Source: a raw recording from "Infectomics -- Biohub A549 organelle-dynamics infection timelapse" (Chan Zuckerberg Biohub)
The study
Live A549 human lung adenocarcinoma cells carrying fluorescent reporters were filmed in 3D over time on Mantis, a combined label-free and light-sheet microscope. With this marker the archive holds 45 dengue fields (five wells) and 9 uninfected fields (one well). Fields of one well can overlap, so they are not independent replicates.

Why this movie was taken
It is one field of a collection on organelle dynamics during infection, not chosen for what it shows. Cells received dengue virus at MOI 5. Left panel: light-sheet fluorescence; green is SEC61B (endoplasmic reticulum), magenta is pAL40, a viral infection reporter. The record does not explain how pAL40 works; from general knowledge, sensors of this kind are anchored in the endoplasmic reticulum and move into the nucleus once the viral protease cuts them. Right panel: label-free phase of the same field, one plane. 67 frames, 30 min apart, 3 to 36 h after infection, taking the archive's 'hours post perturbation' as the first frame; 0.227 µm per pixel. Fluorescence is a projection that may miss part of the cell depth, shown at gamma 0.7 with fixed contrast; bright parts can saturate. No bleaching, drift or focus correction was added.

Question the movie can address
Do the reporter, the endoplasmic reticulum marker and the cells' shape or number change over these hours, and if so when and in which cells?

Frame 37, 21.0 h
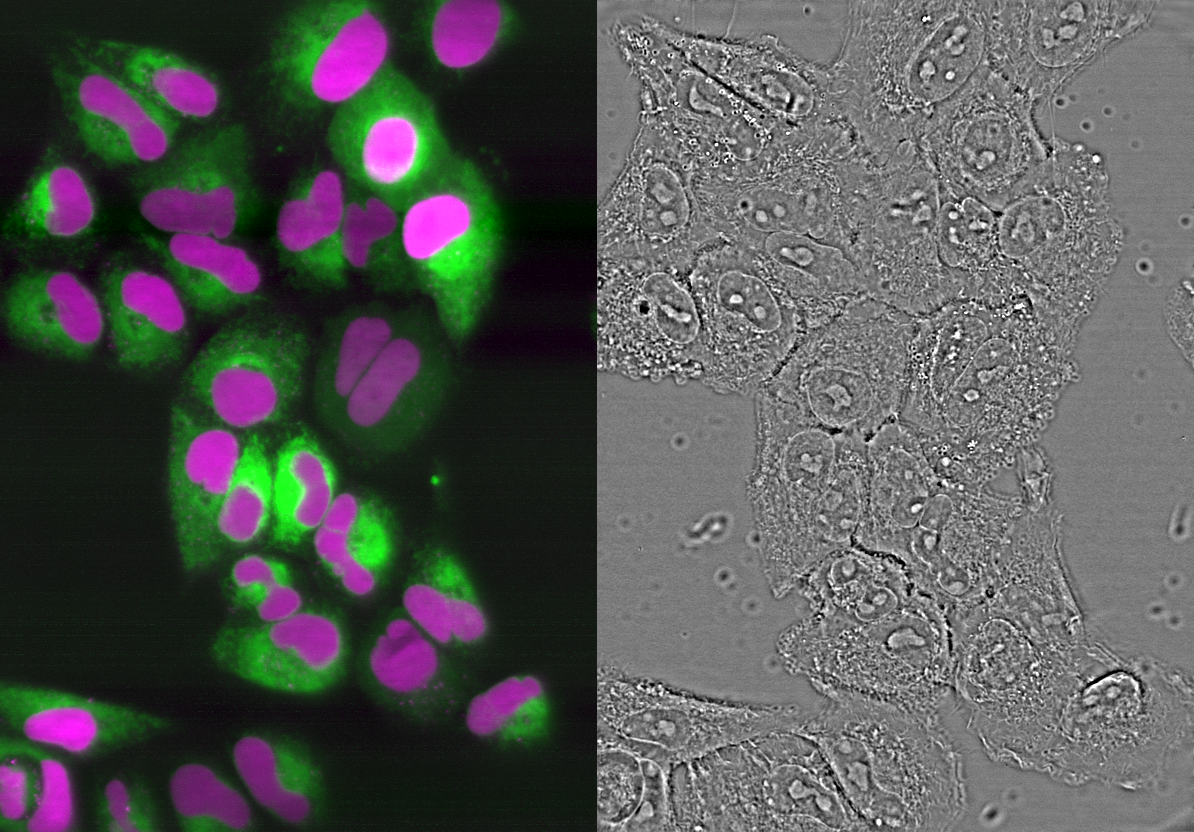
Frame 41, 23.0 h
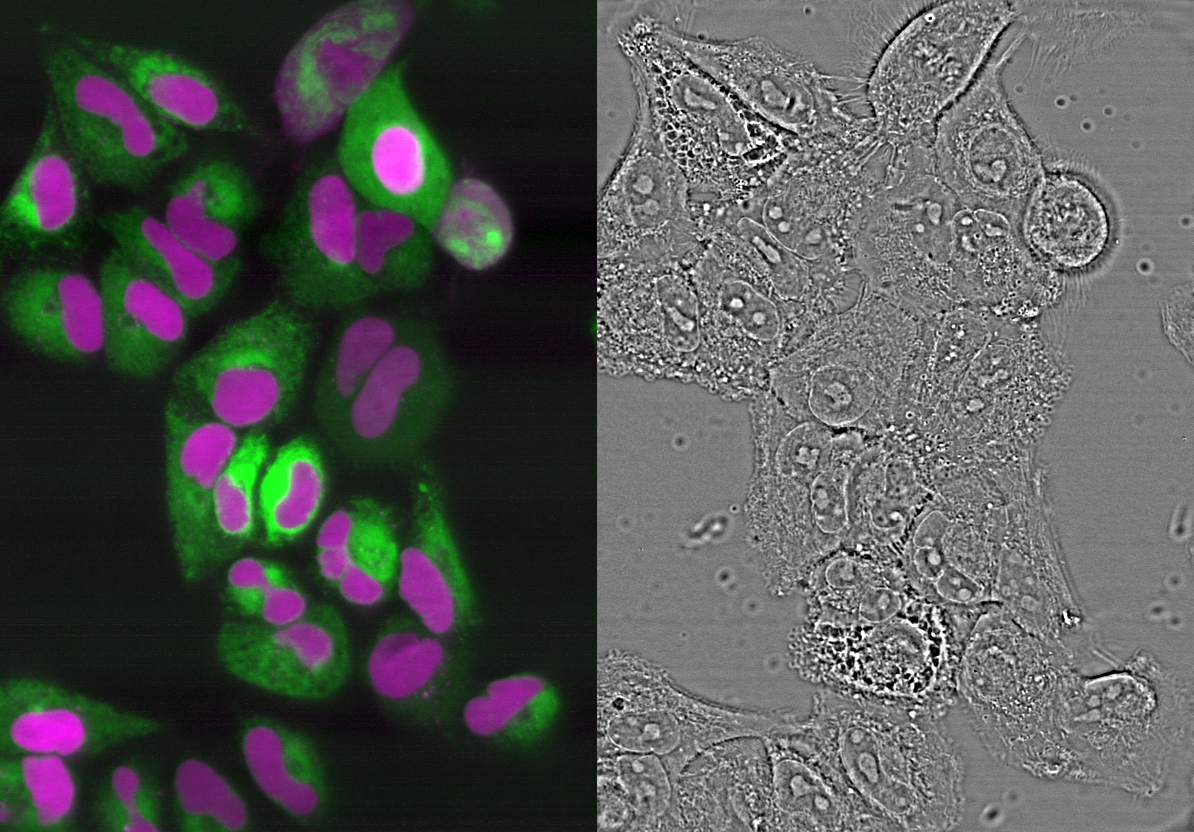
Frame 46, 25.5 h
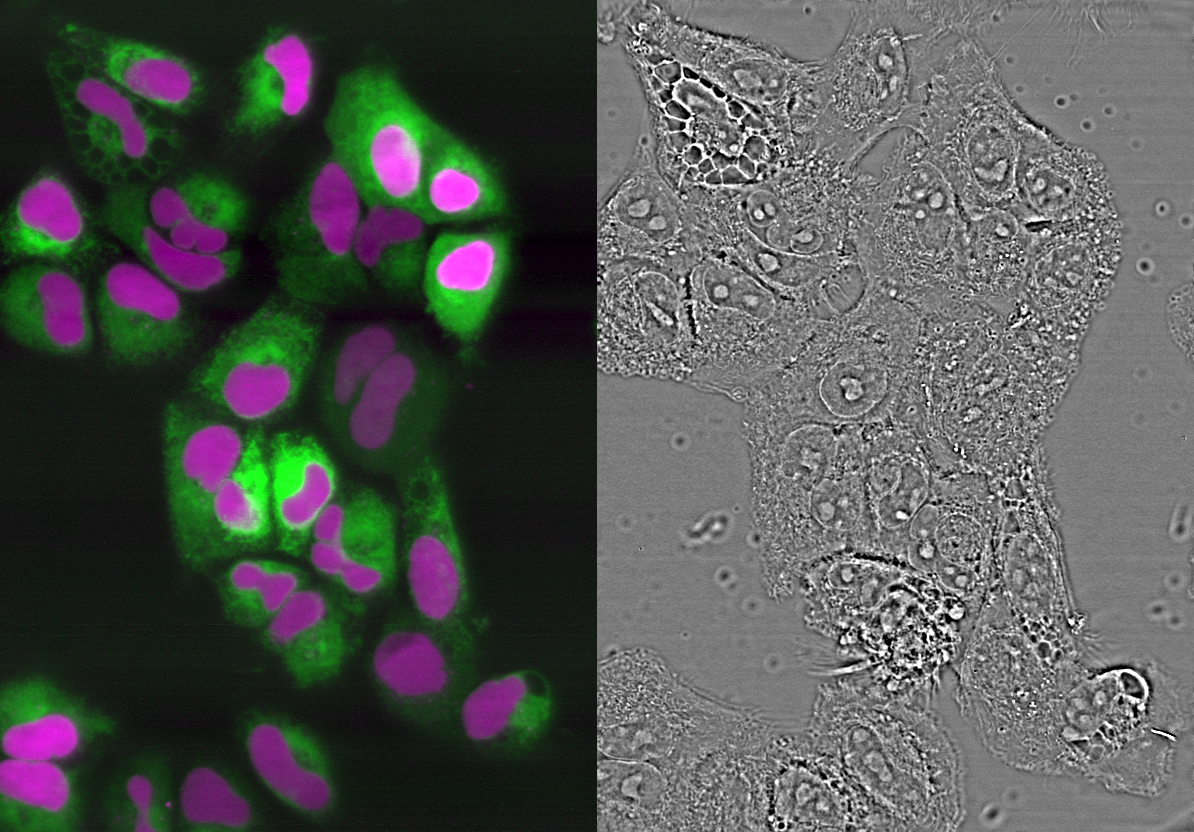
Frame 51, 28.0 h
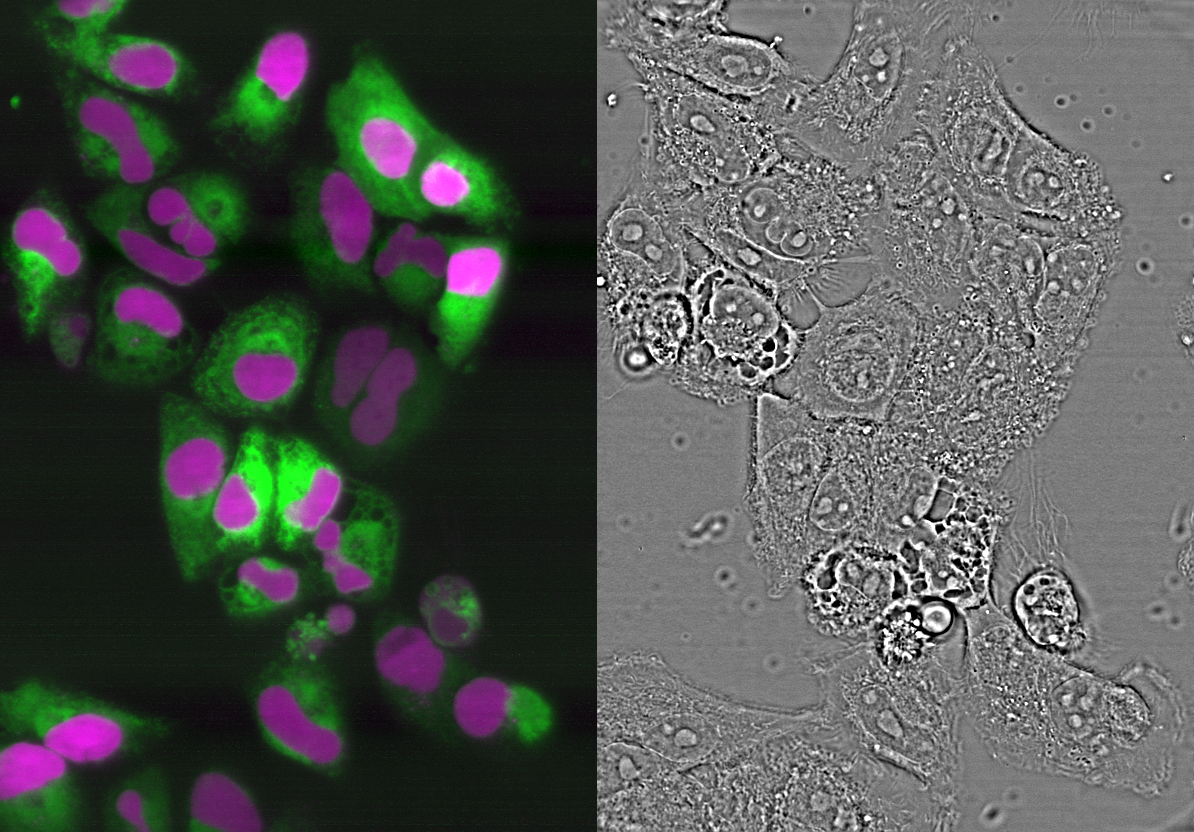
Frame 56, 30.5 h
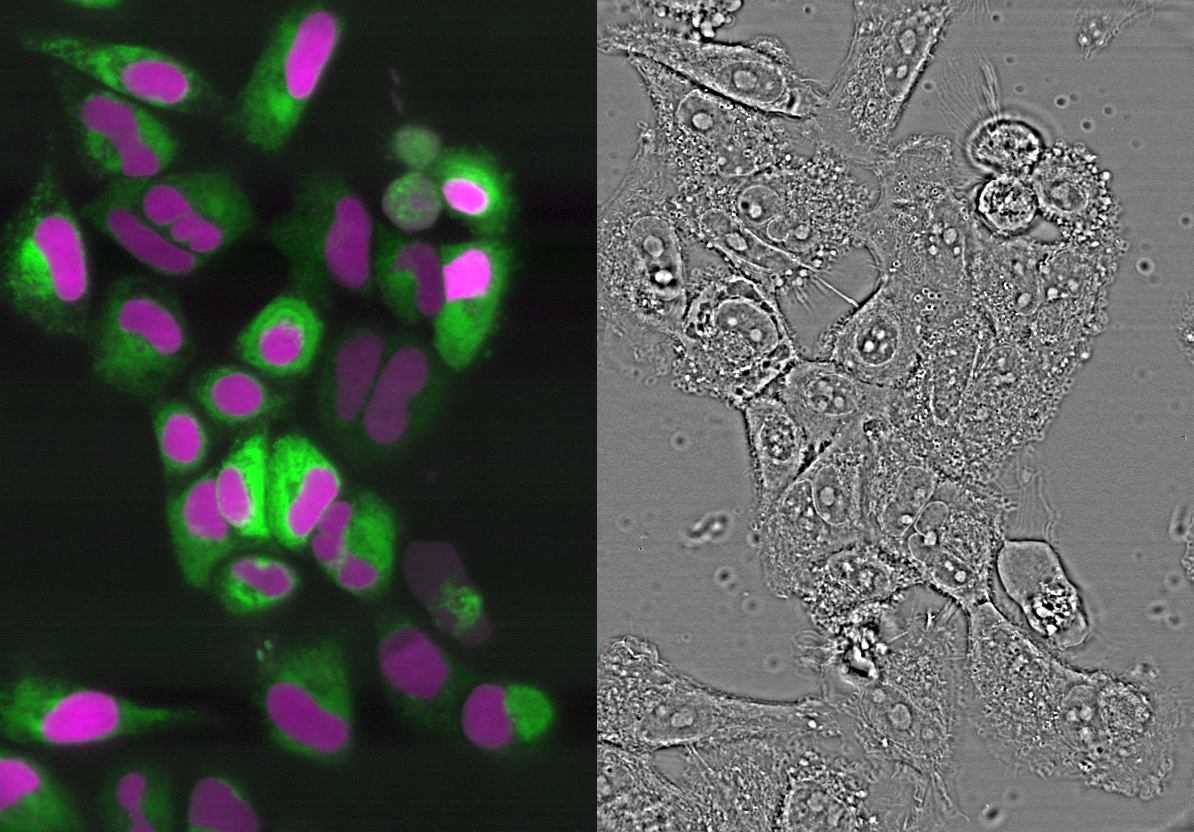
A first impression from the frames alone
An interphase nucleus splits into rounded lobes beside an ER ring, then partly recoalesces. Seen: the nucleus is a single elongated body at 21-21.5 h, two-lobed at 22.5 h, and several rounded lobes by 24.5-30 h next to a ring-like SEC61B patch. By 33-36 h it is a simpler bent or V shape. pAL40 stays nuclear throughout, so no mitosis intervenes, and the sister beside it stays elongated. Inference: a slow, local force, from the centrosome, microtubules, or a growing viral membrane or ER mass, may carve an intact nucleus. Delayed post-mitotic folding does not easily explain onset about 7 h after division.

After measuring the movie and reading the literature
Nucleus folds around an ER hub, infected or not
One nucleus in a dengue-exposed lung cell folded into rounded, probably connected lobes beside a ring of endoplasmic reticulum and later became simpler; it was already dented within about two hours of division, and similar folding was seen in four hand-picked uninfected cells, so infection is not needed for it, though whether infection makes it commoner or longer was not tested.

What could not be tested comes first. No infected-versus-uninfected rate was obtained, because segmentation of dark nuclei failed. The projection cannot prove that lobes are connected. No marker or drug bears on the force responsible.

The shape change itself is real in the one nucleus reported. It is bar-like around 20-21 h, bilobed at 22-22.5 h, carries three rounded segments until about 30 h, and ends as a V. The reporter remains nuclear, so no division intervenes. SEC61B lines the clefts, and reporter signal continues across them. Solidity does not recover at the end: the nucleus has fewer segments but is not rounder.

The history behind the inference fails. The touching nuclei are not sisters; two separate mitotic cells at 14 h supplied one each. Indentation did not begin seven hours after mitosis: by 15.5-16.5 h the nucleus was already C- or heart-shaped, and by 17-18 h the ER ring lay in its concavity. The mother had a cleft before dividing, and the supposedly unaffected neighbour also folded.

Uninfected cells then show that infection is not required. In all three uninfected movies opened, lobed nuclei lie beside an ER focus. Of four such cells followed, three gained or regained lobes without mitosis and one resolved from lobed to oval. Only one went through the full sequence from elongated to three lobes to fewer. These cells were picked because they were lobed, from one well.

Some results lean the other way. The target's three-lobed state lasted about 5.5 h, against about 1.5-2 h in that closest uninfected match, and a second reporter-positive nucleus in the field became more concave late. With so few cells this cannot separate infection from chance. Conversely, strong concavity was absent from about 17 segmented nuclei in one infected field at frame 50 and rare in another.

The surviving part of the interpretation is local deformation beside a cytoplasmic hub. That the hub is the centrosome and its microtubules is inference. Crowding by the adjacent nucleus may contribute, and rotation of a folded nucleus may sharpen the apparent onset, although one-plane phase also shows lobes.

The nearest paper opened describes Zika, and similarly dengue-2, gathering ER into a toroid around the centrosome beside a bean-shaped nucleus (PMC8699624). The uninfected cells caution against taking every ER ring with a concave nucleus for a viroplasm. The record has no paper. I rate this as familiar behaviour, with an untested possibility that infection changes its depth or duration.

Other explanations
1. Viral replication membrane (toroidal viroplasm) is the main cause (about 12%). For: reporter-positive cell, ring-like ER, longer-lasting lobes than in the uninfected match, published Zika/dengue toroids. Against: ring plus lobes in 4 uninfected cells; the ring is present by 17-18 h while lobing waxes and wanes; 0 of about 17 nuclei strongly concave in one infected field at frame 50.
2. Other main causes together (about 8%): squeezing by the apposed neighbour nucleus, defective mitosis giving separate bodies, or dying-cell fragmentation. Squeezing: clefts face the contact at frames 28-31, so it may well contribute. Separate bodies: a single bar between lobed phases and bridged clefts argue against. Dying: the cell keeps its nucleus to 36 h.
3. Projection or rotation, as a contributor rather than an exclusive rival (about 20% that it produces part of the apparent splitting): a folded nucleus turning into view would look as if it split. It cannot produce the SEC61B-lined clefts themselves, and phase in one plane shows the same lobed outline at frames 42-56, but the timing of onset and disappearance may be affected.

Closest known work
Nearest opened: PMC8699624 (passages read; Zika and dengue-2, SNB19 astrocytoma cells). ER gathers into a toroidal viroplasm near the centrosome by 24 h and the nucleus is typically distorted to a concave 'bean-like' shape; dengue-2 forms similar toroids. Same: ring-like ER beside a concave nucleus. Differs: viral markers used, and no reversible multi-lobing noted in the passages read. Left over here: only that a live A549 nucleus passes through several lobed states, and that uninfected cells show ER-focus-associated lobing too; neither is claimed as a discovery.
PMC10754076 (opened, a check: none of the nuclear-shape find terms matched; abstract): perinuclear ER concentration by flaviviruses, microtubule-independent.
PMC516025 (not opened, abstract): cytoskeletal influence on lobulated HL-60 nuclei; differs: granulocytic differentiation.
PMC4350100 (not opened, abstract): post-mitotic nuclear lobulation after YB-1 knockdown; differs: genetic perturbation.
PMC9640912 (not opened, abstract): live ER reporter in dengue infection; ER expansion.

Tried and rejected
Automatic segmentation of dark nuclei in uninfected fields missed most nuclei and outlined gaps between cells, and seeded tracking leaked into gaps; those numbers are discarded, so the uninfected cases rest on direct viewing of cells chosen for being lobed, not a blind count. The ER concavity/ring ratio ranged 0.5-2.4 with few pixels and cannot test ordering. Infected counts at frame 50 include merged nuclei and have no uninfected counterpart. Frame 56 of field_A_2_001000 is dim, an acquisition fault outside the 60-63 window used.

